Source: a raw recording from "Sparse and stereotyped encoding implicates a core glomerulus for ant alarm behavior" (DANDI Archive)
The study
The authors image odour responses across the antennal lobe, the brain's first smell centre, in living ants. They ask how alarm pheromones are represented across its glomeruli and how alike this is between individuals. Ants received alarm pheromones, general odorants or paraffin oil (negative control).

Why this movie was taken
It is one of many trials, from the unilateral alarm pheromone set, and was not chosen for what it shows. A transgenic worker, 92-99 days into adulthood, expresses GCaMP6s in olfactory sensory neurons, whose axons end in the glomeruli; brightness rises with calcium. The alarm pheromone 4-methyl-3-hexanol (12%) is given from 2.3 to 7.3 s. Right antennal lobe; up is lateral, right is anterior (picture may be rotated or mirrored). Left panel: fluorescence, dim planes brightened. Right panel: rise over the first two volumes, black 0% or less to white +150%; falls are not shown, and movement or depth drift can cause speckle, patches or bright edges. Each frame is a maximum projection of 8 of 33 planes (35-140 µm deep), so depth is lost. Sideways shifts were corrected per plane; bleaching was not. 40 frames, about 1.2 s apart, 0-47.18 s; pixel 0.385 µm.

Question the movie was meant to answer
Does calcium in the antennal lobe change around the odour pulse, and if so where, when and for how long?

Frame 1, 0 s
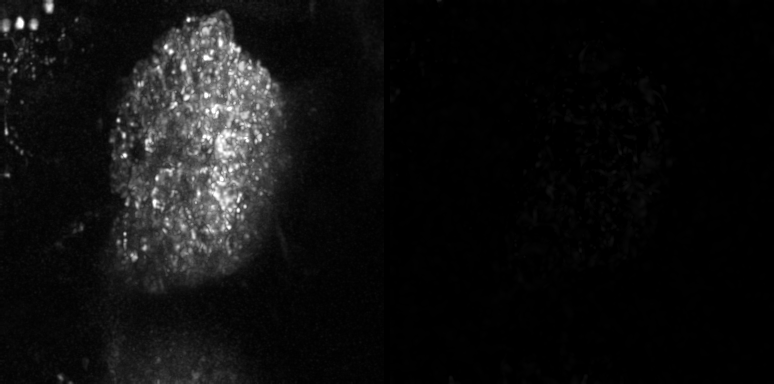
The antennal lobe is resting before any alarm pheromone arrives, and its sensory axons already carry enough baseline GCaMP6s signal to outline the whole neuropil. In ants generally, each olfactory sensory neuron in the antenna chooses mainly one odorant receptor, and axons of neurons sharing a receptor converge on the same glomerulus, where they synapse onto projection neurons and local interneurons. Clonal raider ants have about 500 glomeruli, so an odour can be encoded by which of them activate. When receptors open, spikes invade the axon terminals, calcium enters through voltage-gated channels, and GCaMP6s brightens; the signal therefore reports sensory input, not the lobe's output.

Here the terminals form a dense, granular oval, with bright puncta that are probably axon bundles and varicosities, and a few curved outlines that may be glomerular rims. Terminals toward the anterior middle of the lobe are brightest, but resting brightness also depends on axon density, indicator level and depth, so it does not by itself mean activity. The change map is almost empty, as it must be near its own baseline. The test is whether 4-methyl-3-hexanol, from 2.3 s, recruits a few glomeruli or many, and for how long.

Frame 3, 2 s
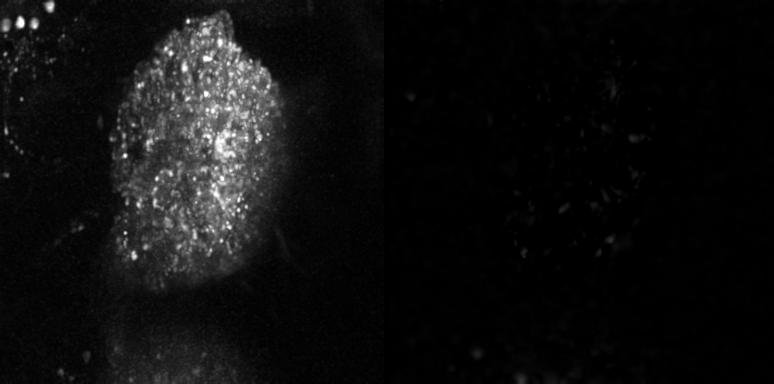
The antennal lobe shows no convincing odour response yet. This volume was scanned at about the moment the valve opened, and 4-methyl-3-hexanol must still reach the antenna, diffuse through the sensilla to the receptors and drive spikes up to the terminals before GCaMP6s can brighten.

The lobe as a whole has dimmed by about 9% since the first volume, which bleaching or a small change of depth could cause. Against this, faint small flecks of increase are scattered over the lobe, mainly its anterior and medial parts, and a few also lie outside it. Fine puncta across the neuropil have changed position or sharpness, while the bright anterior-middle terminals have not brightened. Together these point to the brain shifting slightly, probably in depth, rather than to calcium entry, which should fill compact glomerulus-sized patches. Similar speckle appears at this moment in trials with other odours and other ants, so it is not a mark of this pheromone. A few flecks could still be the earliest axon activity; if so, they should grow in the same places in the next volumes.

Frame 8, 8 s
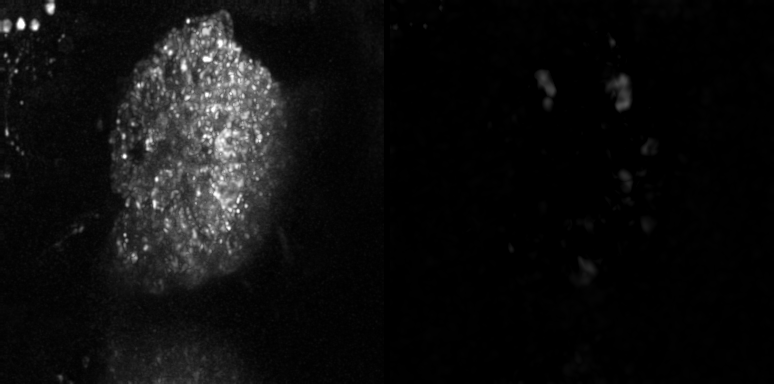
A small set of glomeruli has probably begun responding to 4-methyl-3-hexanol, with calcium entering their sensory terminals. At 8 s the change map shows about six compact patches: the two strongest lie posterolaterally and anterolaterally, and weaker ones lie along the anterior side and at the medial end. The larger patches span roughly 10-15 µm, fitting one or a few glomeruli each, and their rise reaches at most about 50%.

The earlier flecks strengthened at 4 s, then faded by 6-7 s rather than growing in place, which supports brain movement. The posterolateral site is the exception: it rose faintly at 5 s and again at 7 s before strengthening. The others emerged mainly in the last volume, just after the nominal valve closure. Slow odour delivery probably explains most of that lag: another trial of this odour in the same ant also began at 8 s, with patches at the anterolateral and medial sites, whereas two other ants responded by about 6 s, while the valve was still open. A pure response to odour offset is therefore less likely. Neuropil texture also shifted from 6 to 8 s, so depth drift may contribute, but recurrence of the same sites across trials favours calcium.

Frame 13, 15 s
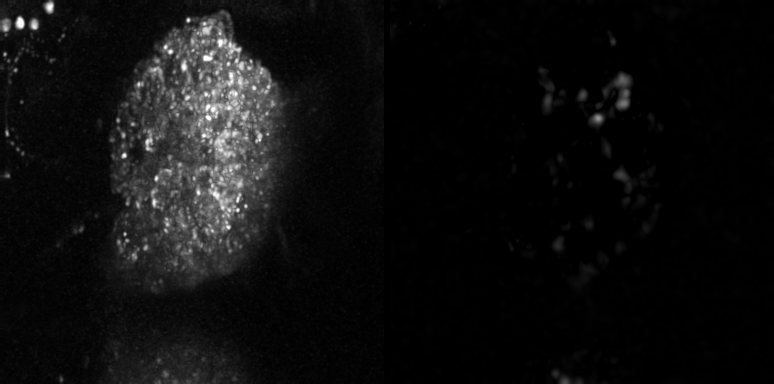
The glomerular response to 4-methyl-3-hexanol reaches its widest extent at about 10 s, stays nearly as wide until 13 s and then declines, so the terminals' calcium outlasts the pulse by many seconds. The anterolateral and posterolateral glomeruli are strongest at 10 s, rising by up to about 80% and 55%, and weaker patches join along the anterior side and toward the medial end. Most stay in the same places across several volumes, which favours calcium over random movement, while much of the lobe shows no rise.

The decay is uneven: medial patches and the outer posterolateral part weaken most by 15 s, while the anterolateral patch remains. This persistence probably reflects lingering odour or continued firing of the sensory neurons more than slow release of calcium by GCaMP6s. In fly sensory axons too, odour-evoked calcium can outlast the stimulus (PMC5960692).

A compact spot only a few micrometres across, between the two lateral sites, is different. It appears at 12 s and by 13 s shows the largest rise so far, about 90%. A few neighbouring puncta sharpen with it, yet the lobe as a whole is unusually still between these volumes, so late recruitment of a few terminals is as likely as local displacement. Patches medial to the lobe, at the field edge, rise at 10-11 s and start to fade with the response, but they were absent in another trial of this odour in the same ant, so their origin stays uncertain.

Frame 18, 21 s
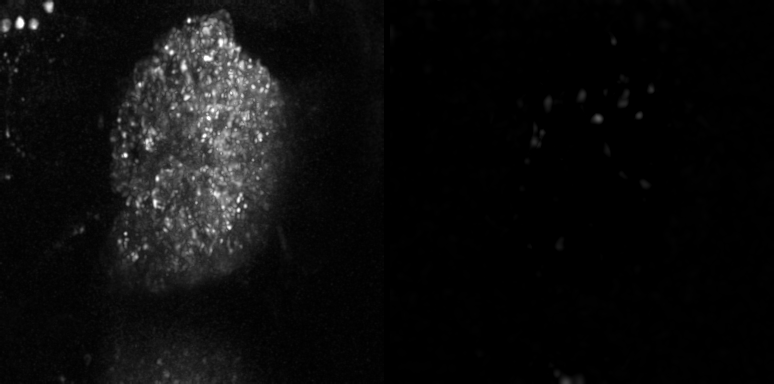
The sensory terminals are returning toward resting calcium, and by 21 s, nearly 14 s after valve closure, most of the response to 4-methyl-3-hexanol has gone. The broad medial patches disappear first, by about 17 s, while the anterolateral glomeruli fade step by step to a faint remnant, their signal having halved in about 6 s. Such a smooth, in-place decline fits odour clearing from the sensilla, firing slowing and calcium being pumped out of the axons. It is slower than GCaMP6s decay alone would allow, since indicators of this type lose calcium at about 1-5 per second (PMC5138832).

The lobe as a whole also dims by about a tenth over this interval, several times faster than in the preceding six seconds. Steady bleaching should not speed up like this, so a weak widespread activation ending, a fall in resting activity, or slow depth drift may contribute.

What remains is mostly compact spots a few micrometres across, smaller than the earlier glomerulus-sized patches. The spot between the two lateral sites outlasts the anterolateral response because it began about 4 s later; it halves at nearly the same rate, so late activity in a few terminals is as plausible as displacement. A new posterior cluster that appears around 18 s along with small anterior flecks does not follow this decay and is more likely axon puncta shifted by slow depth drift.

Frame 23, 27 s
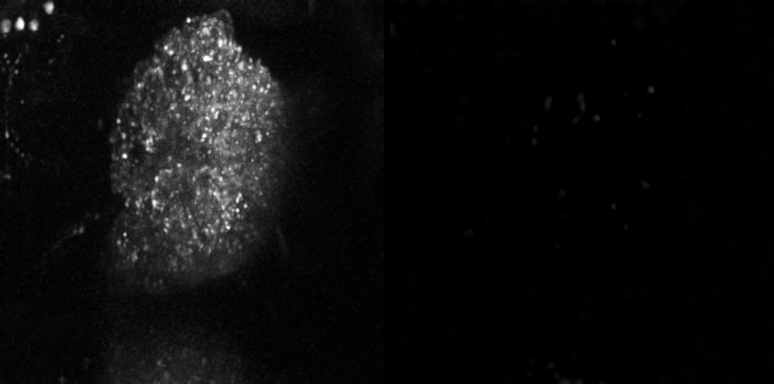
The sensory terminals have essentially finished their response to 4-methyl-3-hexanol. The last anterolateral remnant fades over about 22-25 s and is gone by 27 s, nearly 20 s after valve closure, with no second wave of glomerular activation. Input from the antenna has therefore probably fallen close to its pre-odour level, as odour leaves the sensilla and the axons pump out residual calcium. Because bleaching is uncorrected and falls are not shown, a weak lingering rise or a drop below baseline could be missed.

The remaining increases are isolated spots, including one at the anterior edge, the one between the two former lateral sites and the dimmer posterior cluster. They flicker and change shape between volumes, and a few faint flecks appear anteriorly at 25 s while fine puncta in the neuropil alter in sharpness. This strengthens the reading that they are mostly slightly displaced axon varicosities, though persistent calcium in a few terminals cannot be excluded.

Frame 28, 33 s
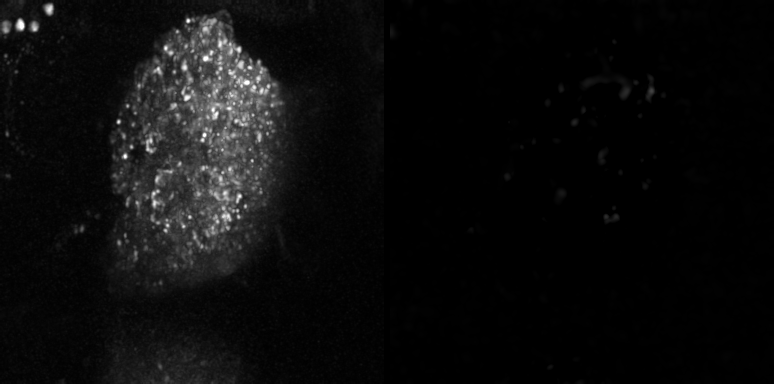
The sensory terminals show no renewed glomerular response; the dominant change is probably the brain settling into a slightly different depth. Between 27 and 28 s fine varicosities across the lobe change sharpness together, and small ring-like profiles become clearer, without the neuropil brightening overall. Most of this new texture persists to 33 s, and the beaded fibres outside the lobe, posterior to it, become fainter over the same period. Such a coordinated change is easier to explain by tissue displacement than by odour-driven calcium in particular receptor classes.

Increases at the anterior edge strengthen by 30-31 s, and small central and medial spots recur over several volumes. Persistence alone therefore no longer favours calcium, because a lasting shift would produce it too. Anterolaterally, faint traces of increase appear at 30 s, vanish at 31 s and return at 33 s as an arc about 20 µm across. They show when the varicosities depart further from their starting arrangement and vanish when these partly return, and they trace a curve instead of filling a glomerulus. Both features suggest a displaced rim or axon bundle, but weak late calcium there cannot be excluded.

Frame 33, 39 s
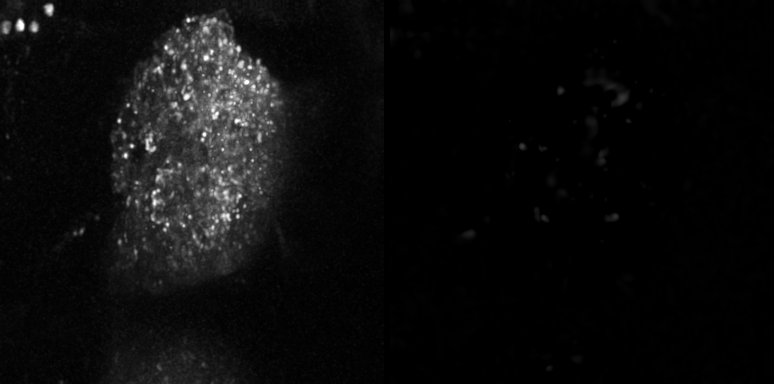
The lobe stays without a broad glomerular response, and its slow change of depth probably continues. Individual varicosities gain or lose sharpness while most of the neuropil holds steady. Near the posterior edge, one bead gradually stands out and accounts for a new spot of increase. Outside the lobe, the thin row of beads far posterior nearly vanishes, while a beaded fibre closer to the lobe shows a rise. Opposite changes in neighbouring fibres fit tissue moving through the imaged planes better than shared sensory input.

The anterolateral site is less clear. The arc gains a compact patch roughly 10 µm across at its anterior end by 34 s. The patch is strongest around 35-36 s, then returns to a weaker curve by 39 s, while the anterior-edge spots fade. Transient calcium in a small group of terminals is therefore possible, perhaps spontaneous firing or late odour input, but displacement remains equally plausible. Faint central streaks at 38-39 s are too diffuse to assign to a glomerulus.

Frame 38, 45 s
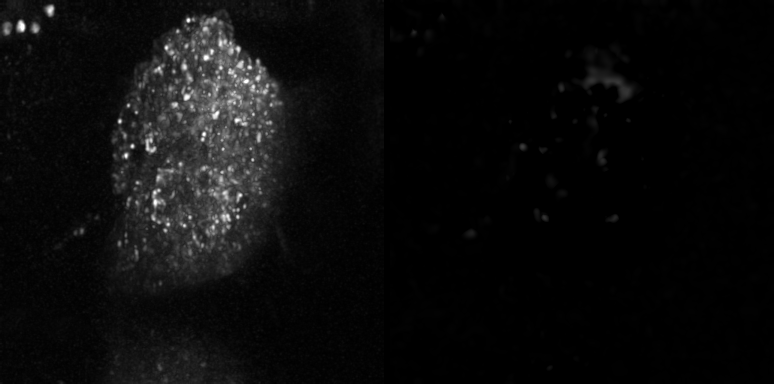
Most of the antennal lobe stays at rest, but fluorescence rises again in the anterolateral terminals, about 35 s after the odour valve closed. The weak arc strengthens at 40 s, then spreads laterally by 41 s into a diffuse patch about 20 by 15 µm, which persists with fluctuations to 45 s. Its anterior end lies over the site that responded to the odour.

A hazy rise spanning several neighbouring glomeruli could mean calcium entering their sensory axons through spontaneous firing or lingering odour. Slow tissue displacement is more likely: the patch builds long after the pulse, lies close to the lobe's margin, and curves around a sharply bounded area with no rise, where any fall would be hidden. It is also largest while the varicosities elsewhere in the lobe lie furthest from their starting arrangement.

Elsewhere, central and posterior spots strengthen and weaken between volumes without moving, and the resting varicosities keep nearly the same arrangement from one volume to the next. These terminals therefore show no coordinated recruitment, and the late change remains local.

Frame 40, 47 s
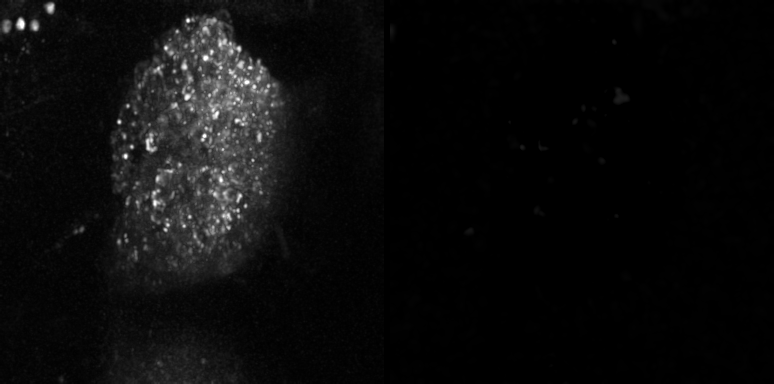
The late anterolateral rise collapses almost completely between 45 and 46 s, leaving a small curved remnant and then a faint patch at 47 s. The odour-evoked signal in this region needed about 6 s to halve. The indicator alone could lose much of its signal within one 1.2 s volume, since sensors of this type release calcium at about 1-5 per second (PMC5138832), so the speed does not rule calcium out. The late rise was nevertheless probably mostly tissue displacement, because the lobe moved at the same moment.

By 47 s, unrelated spots across the lobe weaken together, while the sensory varicosities change sharpness, ring-like outlines emerge posterolaterally, and the overall arrangement comes closer again to the one at the start. This coordinated change again points to the brain shifting in depth, here partly back, rather than several receptor classes falling silent at once.

The movie ends with the sensory terminals near rest. Its most credible calcium event remains the sparse response to 4-methyl-3-hexanol, widest near 10 s and largely over by 21-27 s. Without a paraffin oil trial here, its odour specificity remains untested.

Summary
Olfactory sensory neurons carry antennal odour signals to glomeruli, usually one receptor type per glomerulus. Firing brings calcium into their terminals and brightens GCaMP6s, so the movie shows the lobe's input rather than its output. Terminals started near rest, and flecks at 2-5 s faded, probably reflecting movement. A posterolateral site rose weakly at 5 and 7 s. By 8 s, about six compact patches of one or a few glomeruli each had risen, strongest posterolaterally and anterolaterally. The response was widest from 10 to 13 s, with rises up to about 80% anterolaterally, while much of the lobe showed no rise. Medial patches faded by about 17 s and the anterolateral remnant between 22 and 27 s, as odour probably cleared and axons removed calcium. A tiny spot between the lateral sites rose later, at 12-13 s, by about 90%, then decayed at a similar rate. Varicosities later changed sharpness together, notably at 27-28 s, suggesting depth drift. An anterolateral arc, first traced at 30-33 s, grew into a patch at 40-45 s while the varicosities were furthest from their starting arrangement. It collapsed between 45 and 46 s as they began to return. By 47 s only faint spots remained.

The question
Partly answered. Calcium very probably rises in a small set of glomeruli around the odour pulse, mainly posterolateral and anterolateral, with weaker sites along the anterior side and medially. The rise is clear at 8 s, just after valve closure, is widest at 10-13 s, declines by 15-21 s and is essentially gone by 27 s. Compact patches that persist in place and fade smoothly support calcium. So does a second trial of this odour in the same ant, where anterolateral and medial patches rose at the same sites and also at 8 s. Sparse alarm pheromone responses are the rule in this species (PMC11265976). Exact onset and duration remain uncertain because odour arrival was not measured and depth drift and bleaching contribute. The late anterolateral patch follows tissue displacement and does not establish a second response. Without a paraffin oil trial, odour specificity is untested, and falls are hidden.

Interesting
1. The anterolateral site may prefer the alcohol. In this ant it rose strongly to 4-methyl-3-hexanol in two trials but showed no comparably strong early response to 48% 4-methyl-3-heptanone, which drove a posterolateral site within about 3 s of valve opening. Other work describes one glomerulus that responds to alarm alcohols but not this ketone and another that responds broadly (PMC11265976); matching them to these sites is a guess. Confidence is low to moderate, given three drifting trials. Repeated trials of both odours with glomeruli identified plane by plane would test it. The earlier start of the posterolateral site was not clear in the second trial.

2. The anterior-middle terminals, brightest at rest, had lost almost half their brightness by 27 s, against about a quarter for the lobe as a whole. The same site began bright and dimmed similarly in two other trials of this ant, one with a different odour, so the loss recovers between trials. Their neurons could have high spontaneous firing that drops during imaging, but reversible bleaching or a recurring depth drift is at least as likely. Confidence is moderate that the dimming recurs and low about its cause. Odour-free trials with signed change maps and a calcium-insensitive reference marker would separate these.

3. Beaded fibres lie posterior to the lobe; the far row fades to about a fifth of its brightness while a nearer one rises. They could be labelled axons bypassing or approaching the lobe. Confidence is moderate that they are neurites, but low about their identity, and their changes are probably displacement. Tracing them in fixed brains with antennal dye fills, then imaging them with depth correction, would test both.

